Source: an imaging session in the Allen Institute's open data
# What a repeating grating holds down: pause cells and recruited cells in a running mouse's visual cortex

For 27 minutes a running mouse watched the same striped pattern flash about every 0.7 seconds. Now and then the screen stayed grey for a full second. By the end of that second its visual cortex was more active than during the pattern itself. One neuron in five, mostly quiet until then, climbed through the pause and was shut off when the stripes returned.

This looks like cortex announcing that an expected event has failed to happen. Much of the evidence here fits a plainer reading: the flashes hold a large group of cells down, and in the pause they rebound. Two other surprises came with it. Repetition recruited about as many cells as it weakened, and the mouse's running speed turned out to be tuned to the orientation of the stripes.

## The circuit and the experiment

Primary visual cortex (V1) receives the eye's signals through the thalamus and passes them to higher areas, among them its neighbour, the lateromedial area (LM). In both, excitatory cells are restrained by several kinds of inhibitory interneuron. Parvalbumin (PV) and somatostatin (SST) cells inhibit them directly. VIP cells mainly inhibit SST cells, and so can lift inhibition.

The recording comes from the Allen Institute's OpenScope programme. A four-month-old male mouse carried a calcium indicator, jGCaMP8s, confined to the cell bodies of excitatory and inhibitory neurons alike. V1 and LM were imaged together about 11 times a second, at depths near 60, 200, 300 and 400 µm. These correspond roughly to layer 1, layer 2/3, the region around layer 4 and upper layer 5. The account covers 1,236 cells. Response sizes are in standard deviations (s.d.) of each cell's own signal.

The mouse had no task. It saw drifting gratings lasting 0.37 s in three settings:

- **Steady.** One grating, the standard, repeated with grey gaps of 0.33 s. Rarely it came early, came late or was left out. The longest delays and the omissions gave 70 pauses of about one second.
- **Mixed.** Fourteen drift directions, with occasional omissions and stationary gratings, appeared in the same rhythm for six minutes before and six minutes after the steady block.
- **Irregular.** Later, the standard appeared with unpredictable gaps, a third of them a second or longer.

Other stimuli included back-to-back gratings, a noise movie and small patches for mapping receptive fields. The cortex was ordinary in the usual respects: 58% of cells distinguished grating directions and 76% responded repeatably to the movie. The mouse ran for 82% of the 73 minutes and covered 1.1 km. Most of what follows therefore describes cortex during locomotion.

## 1. A fifth of the cells climb through the pause

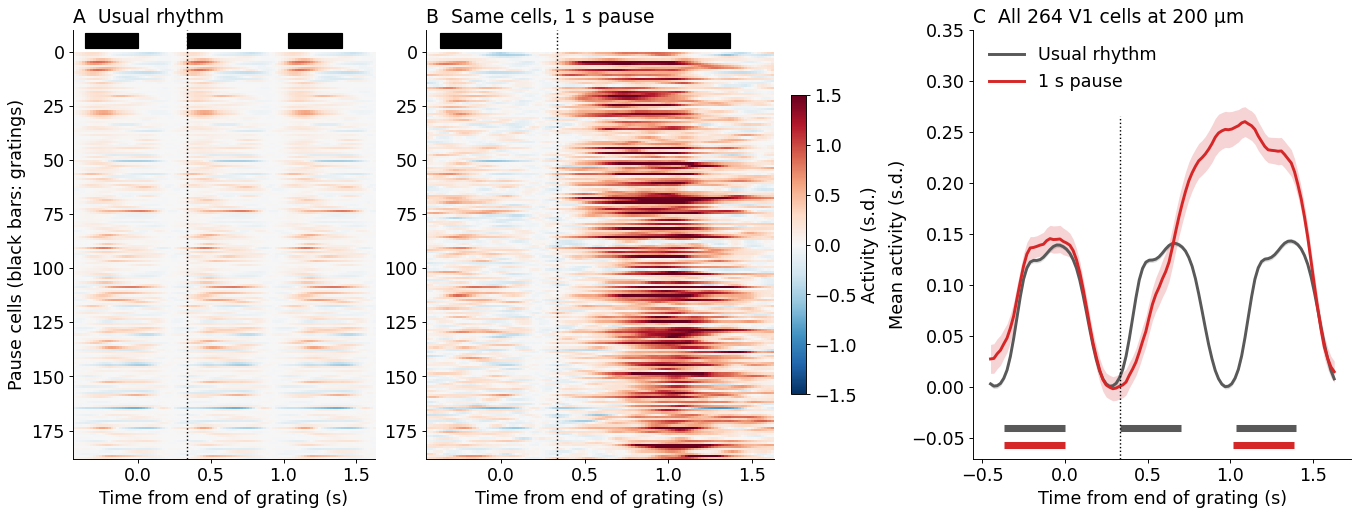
*A, B: 188 cells chosen and ordered by their activity during omissions, shown in the usual rhythm and during a separate set of long delays. C: the average of all cells in the plane with the largest rise. Bars mark gratings. The dotted line marks when the next grating was due.*

During pauses, 252 cells (20%) rose above their activity in both the usual grating and the usual gap. Ordinary stretches of the rhythm, treated as if they were pauses, yielded no such cells. These pause cells were largely separate from the 375 cells driven by the standard, with only 49 belonging to both groups. Of 188 cells identified from omissions alone, 187 also rose during the long delays.

By the end of a pause the whole population had risen 1.4 times as far as it did for the much-repeated grating. The ratio was 1.8 in layer 2/3 of V1. In LM it was 0.7 at the same depth but about 3 near 300 µm. Pause cells made up 22%, 22%, 27% and 9% of cells from the shallowest depth to the deepest. The deepest planes were also noisy, which probably explains part of their low share.

Each cell kept its own pace. The typical one reached half its peak 0.66 s after the last grating ended, and most did so between 0.46 and 0.82 s. Their order was preserved between omissions and delays (rank correlation 0.71). Once the grating returned, their signal halved within about a quarter of a second.

Single cells were unreliable: the typical one clearly exceeded its usual range in only 11% of pauses. Together, however, they marked 69 of the 70 pauses, at a threshold crossed by 1% of normal cycles. A strong pause in V1 was also a strong pause in LM (correlation 0.66, unchanged after allowing for speed and pupil size). The two areas probably share an input or amplify one another.

Movement and background glow do not explain the rise. It was ten times larger in cell bodies than in the surrounding tissue. It was the same size whether or not the mouse slowed, and in pauses with more or less eye movement.

## 2. The climb does not need a broken prediction

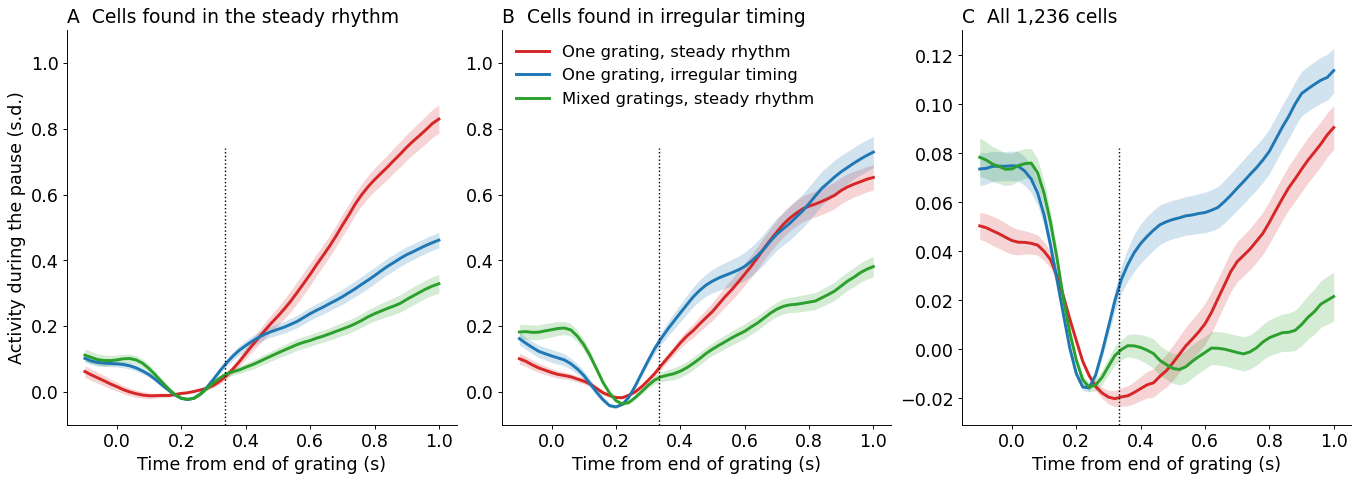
*Activity during one second of grey screen in the three settings. A and B use pauses other than those that identified the cells. Shading is the standard error across pauses.*

A pure error signal should wait until the grating is known to be missing. The pause cells did not wait. On normal cycles they were already rising 0.3 s after the grating ended, just before the next was due, and that grating then cut them off. A pause let this rise continue.

An error signal should also fade when long gaps are common. Yet 91% of pause cells still rose during long gaps in the irregular block. A set of 111 cells identified in that block climbed equally far in both settings: 0.62 s.d. with irregular timing and 0.59 s.d. in the steady rhythm. Nor did the climb need long experience of the standard. The first pause, 22 s into the steady block, produced 89% of the average response, up from about a third in the preceding mixed block. No trend followed over the 27 minutes.

Some results resist this simple account. Cells identified in the steady rhythm climbed 0.71 s.d. there, but only 0.39 s.d. with irregular timing and 0.26 s.d. among mixed gratings. Each setting favoured a partly different set of cells: the patterns correlated at 0.5 to 0.6 between settings, against about 0.9 within the steady block. Expectation could supply some of that difference. The mouse also ran for 96% of the steady block and only 12% of the irregular one, but in 15 long gaps with slow running these cells climbed no further than at rest. Recent history did matter: with irregular timing, pause cells climbed about 45% less if the previous gap had also been long. Suppression may build up over closely spaced flashes.

A steady beat alone was not enough. The mixed block was just as regular, yet its pauses produced almost no net rise in the population (0.005 s.d., against 0.065 in the steady block). Some cells climbed while others fell. The irregular block gave the largest net rise, but mainly at rest (0.095 s.d., against 0.016 during running).

Other work offers both readings. Knudstrup and colleagues (2024, preprint) found extra V1 activity when an element of a sequence learned over days was omitted. Nitzan and Buzsáki (2025) found that firing in visual cortex ramps smoothly through omissions, whereas hippocampal cells change abruptly at the expected time. This session resembles their cortical ramps. The likely mechanism is recovery from suppression left by recent gratings, though inhibition was not measured here.

## 3. Pause cells are ordinary visual neurons on the rebound

VIP interneurons are known to be suppressed by familiar images and to ramp up during omissions (Garrett and colleagues, 2020). They make up only a few per cent of cortical neurons, however, too few to account for a fifth of this sample. Many pause cells are therefore probably excitatory.

They also had ordinary visual jobs. Of the pause cells, 68% distinguished grating directions and 88% followed the movie. Among cells with clean signals, they followed it as reliably as the cells driven by the standard did.

The session contained no long blank period. The nearest thing came at the end, when a small patch sometimes appeared far from the recorded receptive fields and the rest of the screen was grey. At those moments the typical pause cell was 1.7 times as active as during the steady rhythm, while the typical grating-driven cell fell below half. Across the 451 cells with clean signals, activity in pauses predicted activity on this nearly empty screen (rank correlation 0.40). Pause cells did not prefer emptiness, however. They were about as active during the movie, or with a patch near their receptive fields (both about 1.9 times).

The repeated grating thus seems to hold them down, but simple release explains only a small part of the climb. In pauses the typical pause cell reached 5.5 times its usual activity, three times its level on the nearly empty screen. That overshoot suggests a rebound. One guess is that VIP cells ramp first, silence SST cells and free this larger population.

## 4. Repetition changes which cells answer the grating

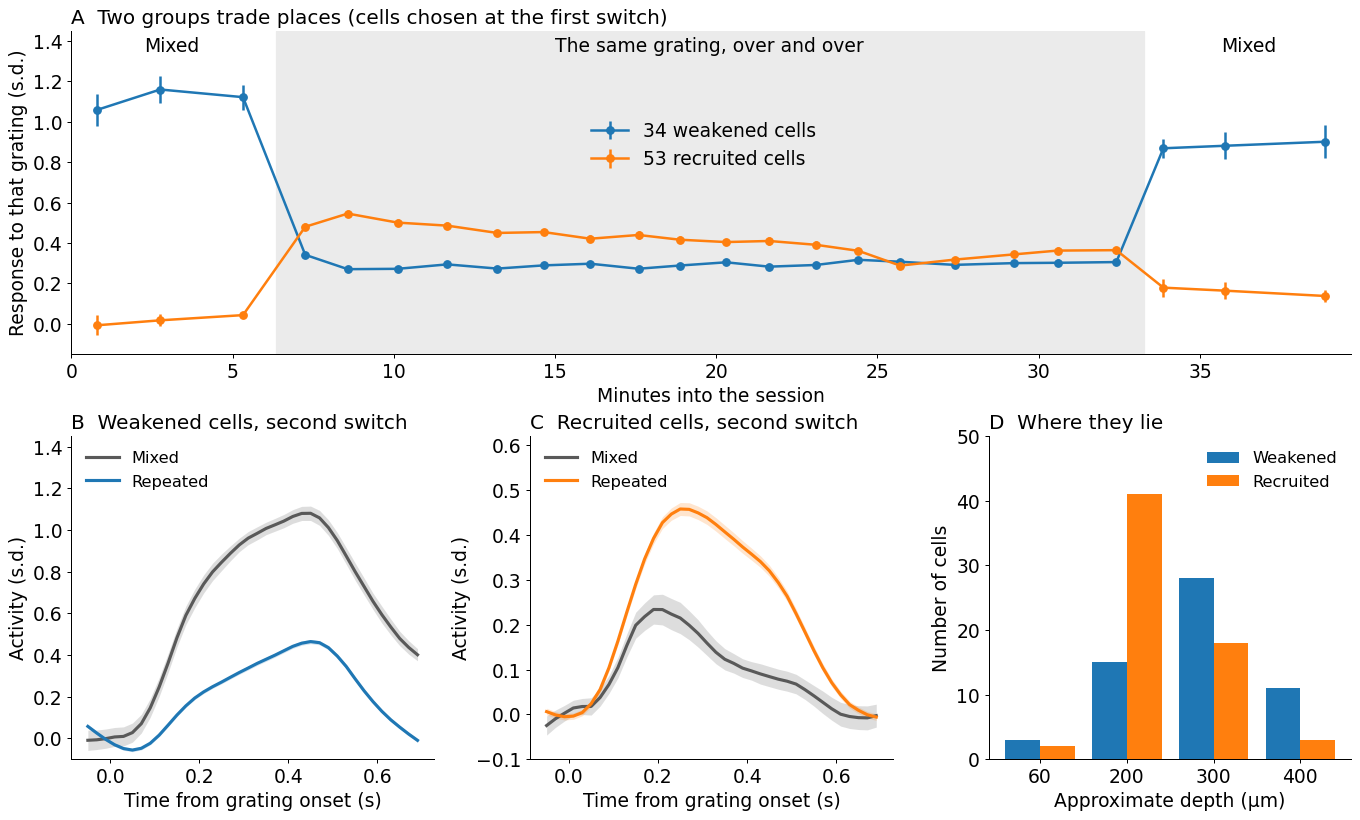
*A: responses to the identical grating while the mouse ran. B, C: the same cells at the return to mixed gratings, which played no part in choosing them. D: depths of cells that changed at either switch.*

Repeated stimuli are expected to evoke weaker responses, but here the average calcium response barely fell. The standard evoked 0.050 s.d. among mixed gratings, 0.068 early in the steady block, 0.047 late in it and 0.054 afterwards. Inferred firing, which stresses large bursts, did drop by about a quarter.

Beneath that average, two groups traded places. When repetition began, 34 cells clearly weakened. Another 53, which on average had not answered the standard at all, began to respond to it. Chance would give about one cell of each kind.

The return to mixed gratings 27 minutes later gave an independent test, with the order reversed and running speed nearly equal (26 and 28 cm/s). The weakened cells gave 0.30 s.d. to the repeated standard and 0.88 to the same grating among others, and 32 of the 34 changed in that direction. Lingering calcium exaggerates this loss; allowing for it leaves a drop of about 40%. The recruited cells gave 0.35 s.d. when the grating was repeated and 0.16 when it was not, and 41 of the 53 agreed. Counted afresh at this switch, weakened cells were the larger group.

The two changes ran on different clocks. Weakening showed by the second flash and settled within about a minute. Recruitment began within a few flashes, peaked after one to two minutes and then faded by about a third. Both had reversed by the standard's first reappearance among mixed gratings, six seconds after the block ended. More than 2,200 repetitions left no clear lasting mark. Cells that preferred the standard kept 99% of their earlier response (95% interval 80–123%), against 110% for cells preferring other orientations.

The groups also differed in depth, though clearly so only with both switches counted. Recruited cells outnumbered weakened cells by 41 to 15 near 200 µm. Near 300 µm the balance reversed, at 18 to 28. Their tuning differed too. About four fifths of tuned weakened cells preferred orientations close to the standard, against about half of tuned recruited cells and 39% of all tuned cells.

Heintz and colleagues (2022) found depressing and sensitizing cells side by side in V1 and traced the difference to their PV and SST inputs. A plausible reading here is that repetition tires the strongest responders in the middle layers. That would withdraw inhibition from less well matched layer 2/3 cells, which then reach threshold.

## 5. A mistimed grating gets no extra response on average

If this cortex enforced a timetable, a grating at the wrong moment should stand out. In the average of the 326 grating-driven cells that were not pause cells, it hardly did. A grating 0.2 s early gave 113% of the usual signal, one 0.15 s late gave 97%, and one after a full pause gave 92%. The excess for the early grating is about what leftover calcium from the previous flash would add. With a rough allowance for that, the three values were 95%, 101% and 93%.

The full pause did change which cells answered. A dozen grating-driven cells more than doubled their response, while about twice as many lost most of theirs. These changes recurred in separate sets of pauses (correlation 0.77). The average then stayed low, at 88% and 85% for the next two gratings. Recruited cells dipped by about a quarter and weakened cells not at all, as if the pause had partly undone recruitment.

The pupil gave no sign of surprise, changing by −0.2 ± 0.4% after a pause. The mouse did slow slightly, by 2.7 ± 1.2 cm/s.

## 6. Running favours the grating, and rest brings a fast rebound

In the mouse's few long rests, its pupil narrowed by about a third. Tuned cells then gave only 46% and 51% of their running response to their preferred grating, in two separate blocks. V1 and LM changed similarly. Such a gain increase during locomotion is well known and is usually attributed to neuromodulators and the lifting of inhibition.

Within continuous running, faster did not simply mean more active. Among cells with clean signals, 24% rose with speed and 26% fell. Half of the recruited cells rose with speed, although the effect of repetition survived allowing for it. Pause activity leaned the other way, shrinking with faster running (rank correlation −0.35) and a wider pupil (−0.32). A burst of arousal is therefore an unlikely source of it.

Sustained rest also changed the timing of the circuit. In the irregular block, when the pupil was small, the population dipped after each grating and sprang back 0.3 to 0.4 s after it ended. This rebound measured 0.062 s.d., against 0.005 when the pupil was wide. It is the early shoulder of the blue curve in the second figure, and it was absent during brief stops in the steady block. It may be one cycle of the slow rhythm that thalamus and cortex produce during quiet wakefulness. Activity in a gap thus has at least two parts, a quick rebound tied to low arousal and a slower climb present in both states.

## 7. The mouse brakes for particular orientations

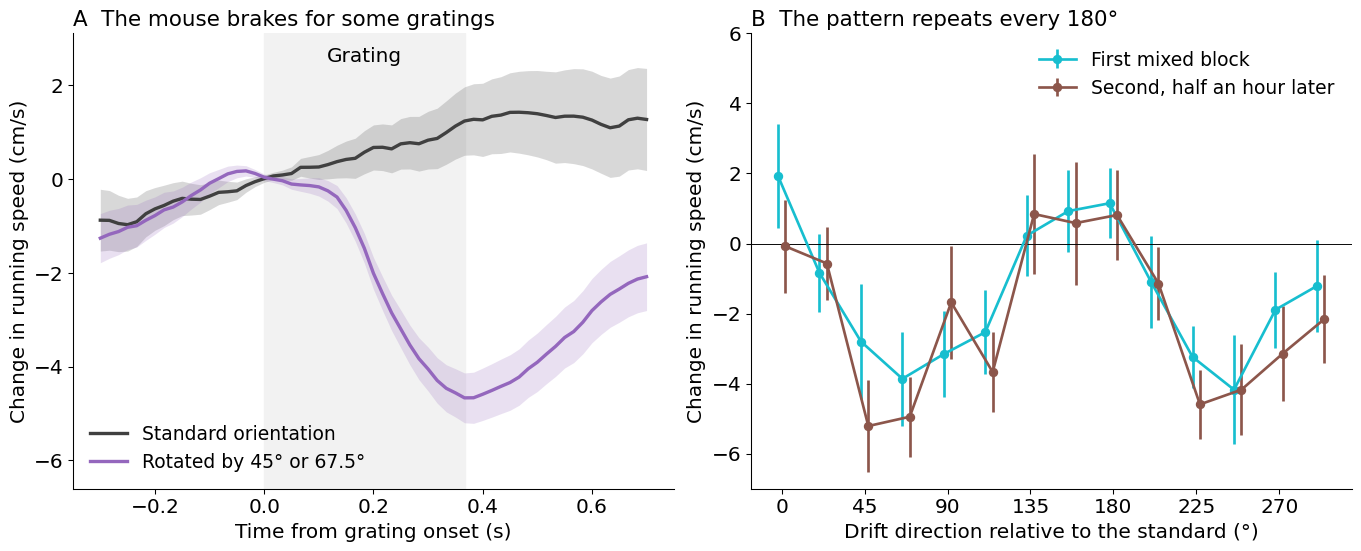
*Running speed around single gratings in the mixed blocks. Shading and bars show standard errors.*

Nothing rewarded the mouse for attending to the screen, yet its legs distinguished the gratings. The most effective stripes, rotated 45° or 67.5° from the standard, slowed it by 4.0 ± 0.5 cm/s, about 12% of its speed. The standard orientation caused no braking (+1.0 ± 0.6 cm/s). The two speed traces separated 0.17 s after the grating appeared.

Opposite drift directions had the same effect, so the behaviour followed the orientation of the stripes and not the way they moved. The profile across 14 directions recurred half an hour later (correlation 0.88). Both blocks used the same order, but the preceding gratings did not explain the effect. It was weaker, and did not clearly recur, when gratings came back to back without gaps.

Mice are known to make small movements when a grating appears. These habituate over days in an orientation-specific way that depends on plasticity in V1 (summarised by Chaloner and Cooke, 2022). The standard may have been familiar from earlier sessions, since it caused no braking even before the steady block. Familiarity is an incomplete explanation, though, because stripes rotated 45° the other way caused no braking either. The average response of V1 or LM to each direction did not clearly predict the braking. The route is unknown; it could run through cortex or through the superior colliculus.

## What this adds up to

In this one mouse, a flashing grating did more than drive the cells tuned to it. It appeared to hold another fifth of the population down, and within a few repeats it began shifting its own representation towards a different set of cells, many in layer 2/3. A downstream area could read from this both that the stimulus was repeating and roughly how long it had been absent. Both signals could arise without the cortex predicting anything.

A contribution from expectation remains possible, because pause cells climbed furthest in the steady rhythm, and regularity, flash rate and running changed together. Separating them would take irregular timing at the same average rate in a mouse that keeps running, with the interneuron types identified.

